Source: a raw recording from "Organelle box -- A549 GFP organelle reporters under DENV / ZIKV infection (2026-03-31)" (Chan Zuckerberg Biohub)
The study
Live human A549 lung adenocarcinoma cells, each well carrying one GFP-tagged organelle marker, are imaged in 3D every 6 h on a spinning-disk confocal, in Dengue-infected, Zika-infected and two uninfected wells. The collection allows organelles to be compared across these conditions.

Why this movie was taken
It is one of 9 fields from well C6, the Dengue well for this marker; nobody chose it for what it shows. Left panel: GFP-RAB11A, a marker for recycling endosomes, as the archive's maximum projection, which may not span the full cell depth; gamma 0.7, fixed contrast, brightest parts may saturate. Right panel: label-free phase of the same field, one plane, reconstructed from brightfield. Four frames at 0, 6, 12 and 18 h after the first; 0.352 µm per pixel, each panel about 210 µm wide. Filming began a few hours after virus was added; exact delay and dose are not given. No channel reports which cells are infected. Cells can move, divide or detach unseen between frames. Bleaching, drift and focus are uncorrected. Fields of one well may overlap and are not independent replicates.

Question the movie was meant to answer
Do the RAB11A signal and the cells' number, shape or arrangement change over 18 h in a Dengue-infected well and, if so, how does this compare with the Zika and uninfected wells?

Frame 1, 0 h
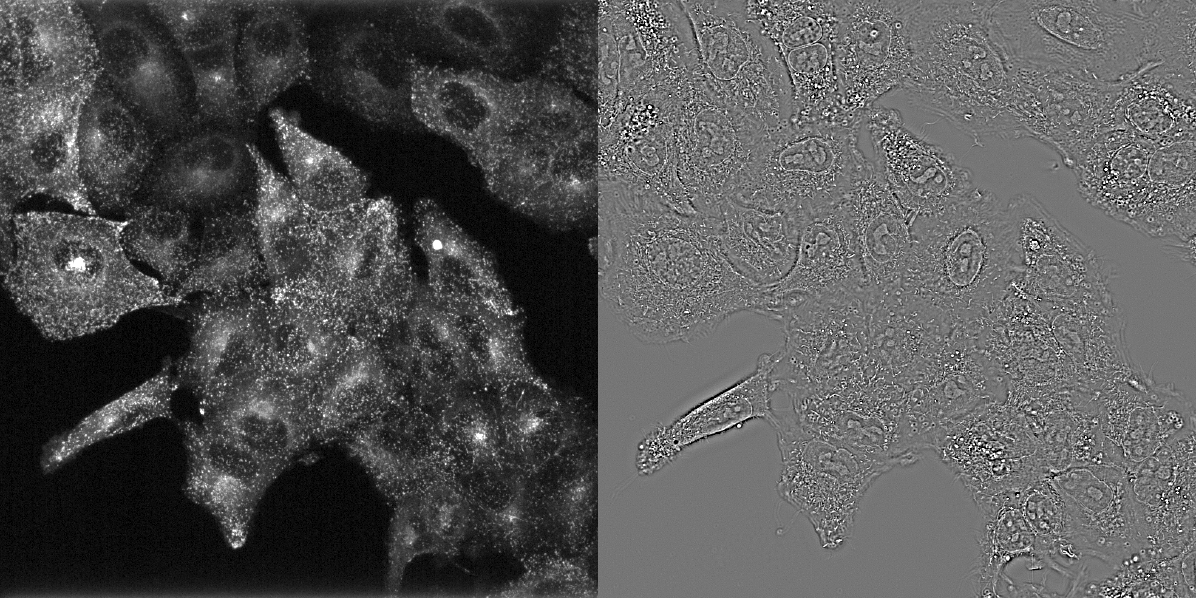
RAB11A is a small GTPase that, in its GTP-bound form on recycling endosomes, recruits motor adaptors and tethers, returning internalised receptors and adhesion proteins to the plasma membrane. In many cells these carriers travel along microtubules between a pericentriolar hub and the periphery. Dengue virus typically enters by endocytosis, fuses from acidified endosomes and replicates on remodelled ER, so RAB11A does not mark virus. In other flavivirus work, RAB11 has been linked to particle transport, and West Nile particles to passage from recycling endosomes to the plasma membrane through Rab8b (PMC11075059). The experiment asks whether this recycling system and the epithelial sheet change as infection may progress.

At this point the recycling system looks intact and dispersed: most cells carry many small RAB11A puncta, and several also concentrate signal beside the nucleus, probably the pericentriolar hub. Expression varies between neighbours. One broad cell at the sheet's edge holds an intense cluster in the middle of a central zone otherwise poor in puncta, and its nuclear outline and nucleoli are hard to make out in phase. It may be entering mitosis with RAB11A gathered near the forming spindle poles, as reported in other cells (PMC12852427), or it may have a compact hub above or below the nucleus. A single round bright body in another cell could be a swollen or aggregated compartment. Puncta also gather at some free edges and tips, consistent with delivery to protruding membrane.

The A549 cells are well spread in connected islands bordering open substrate, with one elongated cell reaching outward. Most nuclei and granular cytoplasm look intact in phase, without widespread rounding, but infection status remains unknown, and virus was already present for hours, so this is not an uninfected baseline.

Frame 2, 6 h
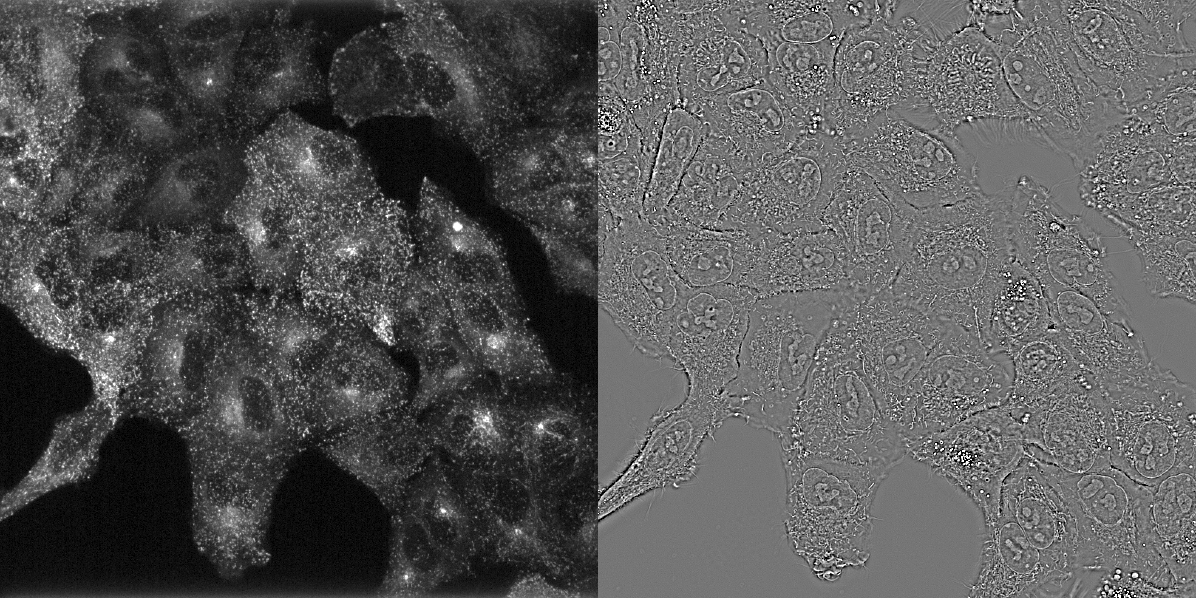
The A549 sheet is spreading and its cells are cycling while the recycling system stays dispersed. Cells now cover about 84% of the field, against 76% at the start: the slits around the broad edge cell have closed, the pointed cell at the upper free edge has a wide front, and the lower projecting cell has lengthened into open substrate with puncta reaching its tip. The outlying cell has shifted outward but keeps a narrow attachment to the island. This fits ordinary epithelial migration, with RAB11A carriers probably returning adhesion proteins and membrane to moving edges, though these frames cannot show delivery.

Beside the upper cleft a cell has drawn in on retraction fibres and lost its nuclear envelope and nucleoli; rod-like bodies radiate around its centre, most like the chromosomes of prometaphase. Its RAB11A is dim, with no hub. Where the broad edge cell lay, its intense cluster is gone and two neighbouring nuclei with clear nucleoli each have a smaller RAB11A focus. That cell has probably divided and each daughter has rebuilt a hub, although hub dispersal or movement between frames remains possible. The round bright body persists in what appears to be the same cell, so it is long-lived, more like an aggregate or stable compartment than a transient carrier.

Phase shows no widespread rounding or loss, so nothing yet points to Dengue damage, but cells may be infected without visible change.

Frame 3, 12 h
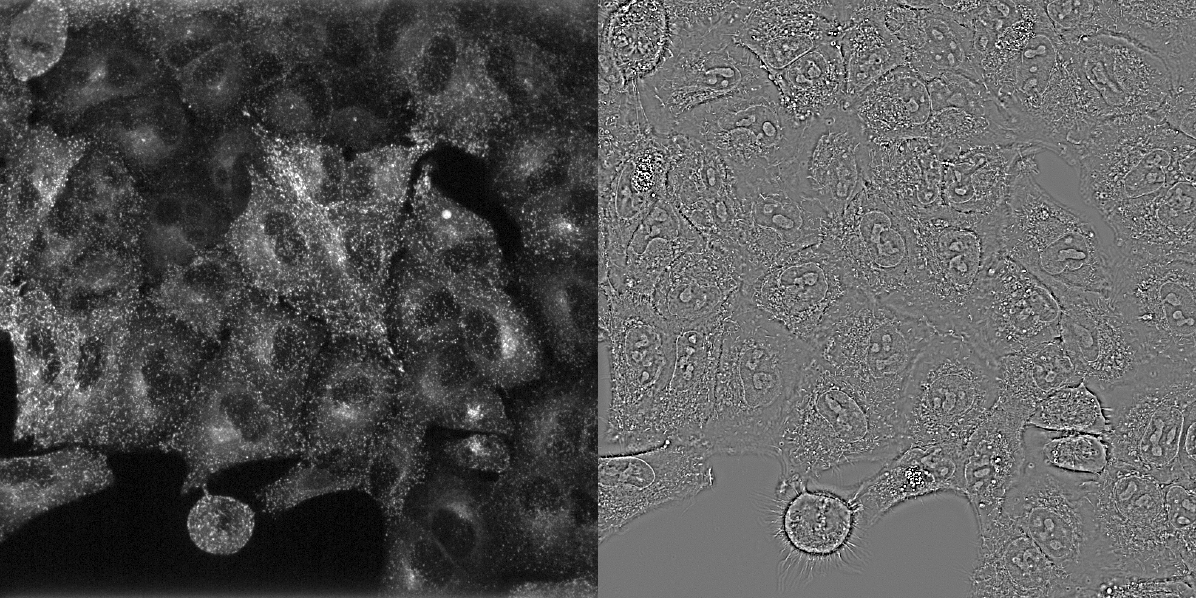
The A549 sheet is closing its gaps, now covering about 90% of the field, and several cells are dividing. Where the projecting cell lay, a cell, probably the same one, has rounded up on radial retraction fibres. Phase shows no nuclear envelope but a bar of dense material across its middle, like a metaphase plate seen edge-on, and its outline is smooth without blebs, so this is very probably mitosis rather than Dengue-induced death. A second rounded cell at the upper edge excludes RAB11A from a central bar about 11 µm long, where a metaphase plate would lie. RAB11A puncta fill both cells without a dominant hub. In other cells RAB11 gathers around the spindle poles at mitotic entry (PMC12852427), but no polar cluster is evident here; later-stage dispersal or the limited projection could explain that.

Two small, compact neighbours face each other across a narrow gap, each with its own RAB11A focus, and are probably new daughters rebuilding their hubs.

Elsewhere, cells have spread into the left bay and upper cleft, consistent with migration and growth. Several strongly expressing cells show less distinct juxtanuclear foci, and the brightest compact foci are about half as many as at 6 h, possibly from hub dispersal or a focus difference. The bright round body still persists. Nothing here is specific to infection.

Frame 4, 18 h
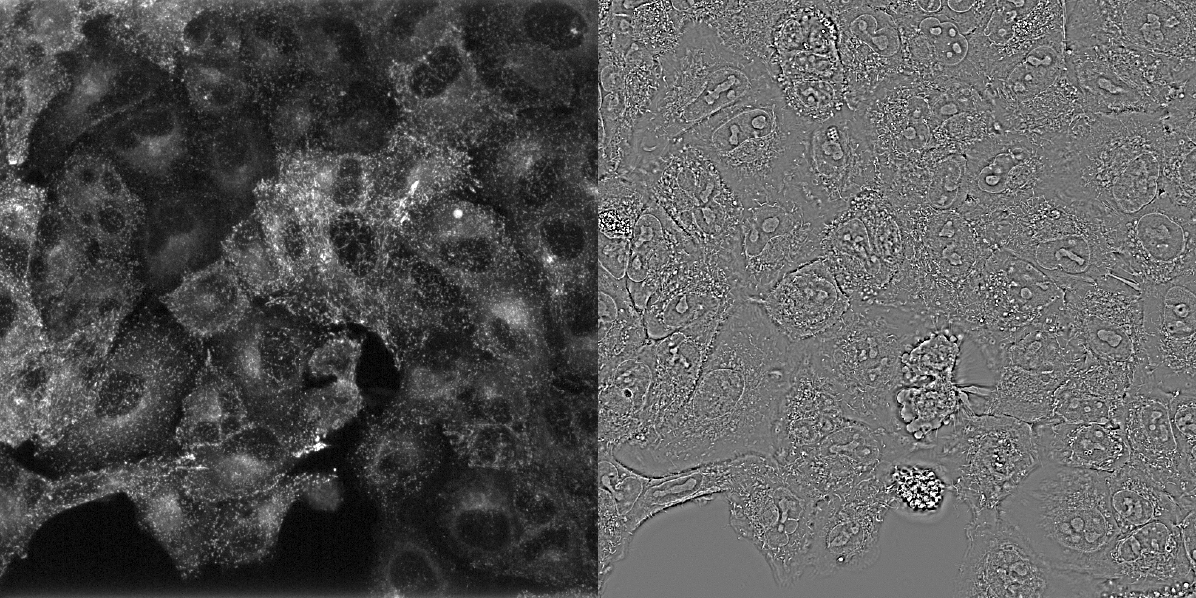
The A549 sheet keeps closing, to about 93% of the field, while cells go on dividing and one appears to be dying. Where the rounded cell stood, two adjoining flattened cells now occupy the lower edge, probably its re-spread daughters, which supports mitosis. An elongated cell from the lower-left group bridges to them, and the right-hand cleft has closed. The two compact neighbours have also flattened and met, with less focal RAB11A.

RAB11A is newly intense in short streaks along the narrowing lower slit and in patches beside the closed cleft. Recycling carriers may be supplying adhesion proteins there, though folded or overlapping membrane could also brighten a projection.

Within the sheet, a cell has contracted beside a new hole, trailing retraction fibres, into two similar blebbed lobes about 20 µm wide joined at a waist where RAB11A is locally brighter. This is most like late cytokinesis: RAB11 endosomes are known to carry membrane to the furrow and intercellular bridge (PMC8933627), and a dividing pair in an uninfected well of this collection blebs the same way around a RAB11A-bright bridge. Death cannot be excluded from one time point. Below it, a compact cell packed with coarse granules has lost its RAB11A puncta and keeps only a weak, diffuse signal. A flat cell with similar coarse granules and ordinary puncta lay there at 12 h, so this cell has probably rounded up and is dying. Most neighbours retain intact nuclei and dispersed puncta, so this field shows no sheet-wide damage. Without infection labels, neither event can be tied to Dengue.

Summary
RAB11A recruits motors and tethers to recycling endosomes, which return receptors and adhesion proteins to the plasma membrane. In these A549 cells it marks dispersed puncta, often with a juxtanuclear focus, probably the pericentriolar hub. Expression varies between neighbours.

At 0 h the cells form spread islands with free edges, and puncta gather at some tips. One edge cell with an intense central RAB11A cluster may be entering mitosis. By 6 h cells have spread into slits and open substrate, two nuclei with separate foci lie where that cell was, and another cell looks like prometaphase. At 12 h the left bay has filled, and two cells have rounded up with signs of a metaphase plate and RAB11A puncta without a dominant hub. By 18 h two flattened cells occupy the place of one, probably its daughters, and the right-hand cleft has closed. RAB11A is then intense in streaks beside the closing gaps, possibly reflecting recycling to new contacts, though membrane overlap could also brighten them. A two-lobed, blebbed body with RAB11A brighter at its waist is probably finishing cytokinesis. A compact granular cell that has lost its puncta is probably dying. Most cells remain intact and keep their puncta.

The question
The movie answers this partly. Within the field, cells cover more substrate (about 76, 84, 90 and 93% at the four times) and probably increase in number, through spreading and apparent divisions at every interval. Entry and exit at the field's borders prevent an exact count of births. RAB11A puncta persist throughout; the brightest compact foci about halve by 12 h and stay fewer at 18 h, though dimmer ones do not, and signal brightens locally beside closing gaps at 18 h. Mean RAB11A over cell-covered area falls by about 10%, but bleaching, focus and the limited projection prevent a biological reading. There is no sheet-wide damage.

This movie alone cannot make the comparison with Zika and uninfected wells. One field of the Zika well and one of each uninfected well also gain cover, and blebbing division, rounded granular cells and RAB11A-bright contacts or edges occur without virus. Two further Dengue fields differ from this one: mean RAB11A rises by about 3% and 20%, within a spread from about 16% lower (Zika) to 9% higher (uninfected). The brightest foci decline in one of those Dengue fields but not the other, nor clearly in the uninfected fields. Nothing seen here is therefore specific to Dengue, but so few fields cannot exclude a modest effect, and no marker identifies infected cells.

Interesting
1. A round RAB11A body a little over 3 µm across persists in what appears to be one cell in all four frames. It could be a GFP-RAB11A aggregate or a swollen, long-lived compartment. Persistence is fairly certain, identity is not. FRAP, correlative electron microscopy and staining for endogenous RAB11A and lysosomal LAMP1 would separate these.

2. The brightest juxtanuclear foci become fewer after 6 h, while puncta remain. Hubs may disperse with crowding, division or infection, or lie outside the projection. Confidence is low, because fields of the same well disagree. Full z-stacks with centrosome and Dengue NS3 or E staining, scored per cell against uninfected wells at matched density, would test this.

3. RAB11A streaks appear beside the closing slit and cleft at 18 h. They could be carriers delivering E-cadherin or integrins to new contacts. The enrichment is visible, but its cause is uncertain, and bright contacts or edges also occur in uninfected wells. Minute-scale imaging with a membrane marker would expose overlap, and dominant-negative RAB11A would show whether closure depends on recycling.

